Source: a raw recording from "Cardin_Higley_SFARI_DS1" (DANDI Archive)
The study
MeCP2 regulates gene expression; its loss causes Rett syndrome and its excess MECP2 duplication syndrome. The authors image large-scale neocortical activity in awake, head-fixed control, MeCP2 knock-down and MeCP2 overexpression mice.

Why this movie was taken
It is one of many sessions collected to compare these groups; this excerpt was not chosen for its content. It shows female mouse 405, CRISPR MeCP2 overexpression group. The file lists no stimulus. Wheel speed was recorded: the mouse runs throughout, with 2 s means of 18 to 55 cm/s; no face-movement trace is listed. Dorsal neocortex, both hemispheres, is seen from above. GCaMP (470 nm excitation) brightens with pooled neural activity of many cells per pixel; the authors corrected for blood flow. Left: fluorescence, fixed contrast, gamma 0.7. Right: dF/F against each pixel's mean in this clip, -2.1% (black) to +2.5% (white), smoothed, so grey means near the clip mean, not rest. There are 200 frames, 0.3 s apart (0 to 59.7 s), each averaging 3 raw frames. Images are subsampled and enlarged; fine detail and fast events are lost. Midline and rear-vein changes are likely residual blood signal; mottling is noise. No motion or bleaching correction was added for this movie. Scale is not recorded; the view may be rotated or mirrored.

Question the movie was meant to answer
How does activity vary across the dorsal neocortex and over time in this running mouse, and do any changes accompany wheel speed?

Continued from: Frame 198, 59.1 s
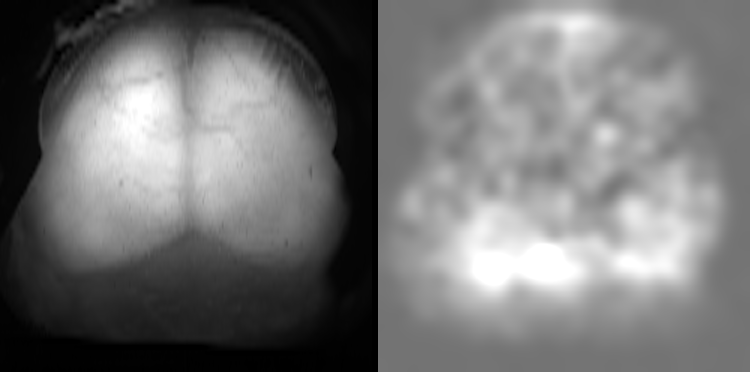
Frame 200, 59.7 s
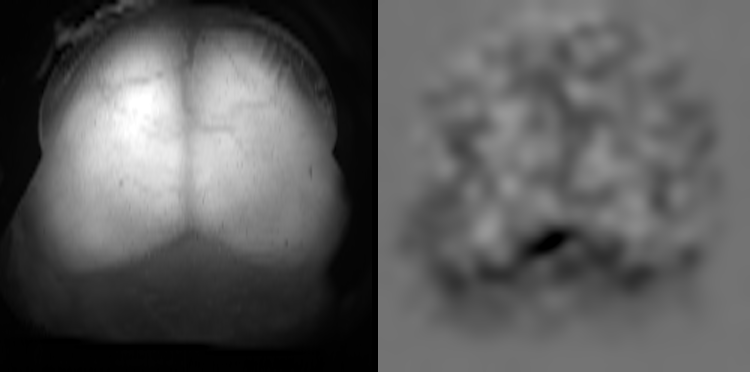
Posterior cortex, probably visual and retrosplenial, loses its surge within 0.3 s, and both hemispheres end the clip near their mean activity. At 59.4 s only weak elevation remains in posterolateral cortex on both sides, while medial cortex is patchily low. This remnant, gone or reduced to mottling by 59.7 s, could be GCaMP still releasing calcium after a modest shared burst. Pooled GCaMP decay could hardly erase the saturated signal in one frame, so less of the 59.1 s peak was probably firing than its size suggests.

By 59.7 s the rear veins are dark, deepest in an oblique strip beside the midline in one hemisphere that was already darkening at 59.4 s. Most neighbouring cortex does not follow, so pulsation or blood volume is likelier than silenced neurons. Over the minute, the better-supported activity comes as brief, often bilateral bursts in changing networks during continuous running. Across the thirty 2 s means, cortex-wide signal is weakly lower when the mouse runs faster (r = -0.36), mostly because the slowest 2 s hold the largest mean activity; without them r is -0.17. Running speed therefore explains little of these bursts.

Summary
Neurons across dorsal cortex take up calcium when they fire, and callosal, thalamic and neuromodulatory inputs can recruit both hemispheres together. In this continuously running mouse, activity came as brief, often bilateral bursts in changing networks, not as one steady raised state. Posterior and medial cortex rose at 3.9 to 4.5 s, frontomedial and central cortex at 12.0 to 12.6 s, and much of posterior, central and lateral cortex at 14.4 s. Medial bursts followed at 20.7 to 21.3, 24.3 and 32.7 s. Paired lateral patches, probably auditory or whisker cortex, fired in both hemispheres at 35.1, 37.5 and 39.6 to 39.9 s; the last joined central cortex, became one-sided at 40.2 s, spread by 40.5 s and left frontal cortex raised and posterior cortex low at 41.1 s. The whole cortex dipped by about 1.2 to 1.3% at 25.5 and 42.6 s, after the two largest bursts. Frontal cortex was lowest at 53.4 s and high at 55.5 to 56.7 s, before a posterior surge at 59.1 s. Rear-vein swings, as at 9.6 and 22.2 s, probably reflect pulsation or blood volume. Surface vessels hardly moved, so in-plane brain movement is an unlikely cause.

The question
The movie shows that activity varies by region and over fractions of a second to seconds: posterior cortex is favoured at 4.2 to 4.8 s, lateral and central cortex at 39.6 to 40.2 s, frontal cortex at 41.1 s, and neither end strongly at 59.7 s. Matching regions of the two hemispheres rise and fall largely together (r = 0.64 laterally to 0.85 frontally). Posterior cortex also follows the rear veins (r = 0.80; frontal cortex 0.19), so its exact sizes are the least certain.

Changes with wheel speed are weak. Across 2 s means, cortex-wide signal is slightly lower at faster speeds (r = -0.36), falling to -0.17 without the slowest 2 s (18 cm/s, 40 to 42 s), which hold the highest mean. Signal also tends to be higher 2 s after faster running (r = 0.47; chance about 0.06 across the lags tried), so no direction is secure. In another session of this mouse, starting to run raised cortex by about 1.5% over rest, and in a control mouse by about 2%, so the same measurement detects running itself. In that other session of mouse 405, faster running also went with lower signal (r = -0.95, nine means); the control did not show this. Two second means cannot time single bursts, and one animal cannot show a MeCP2 effect.

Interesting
Running seems to switch cortical state without activity then rising with speed. Arousal may saturate at modest speeds, or faster running may bring vasodilation that darkens the signal; reports in other mice range from positive to no or negative relations (PMC10120783, preprint). Confidence is low; frame-by-frame speed with haemoglobin imaging across many bouts would test it.

Paired lateral patches recurred at 35.1, 37.5 and 39.6 s, and weakly at 49.5 s, at mean speeds from 38 to 55 cm/s. Because they are bilateral, and the rear veins are dark at 39.6 s, shared firing is likely, with moderate confidence. Whisking, body twitches or running noise could drive them; face video, a microphone and atlas registration would tell.

The two largest bursts, at 24.3 and 40.5 s, were each followed by a cortex-wide dip, about 1.2 s and 2.1 s later. Incompletely corrected vasodilation or a lapse in shared drive could cause this. I favour a mixture, with low confidence because two cases may be chance; simultaneous haemoglobin imaging and electrical recording would separate them.

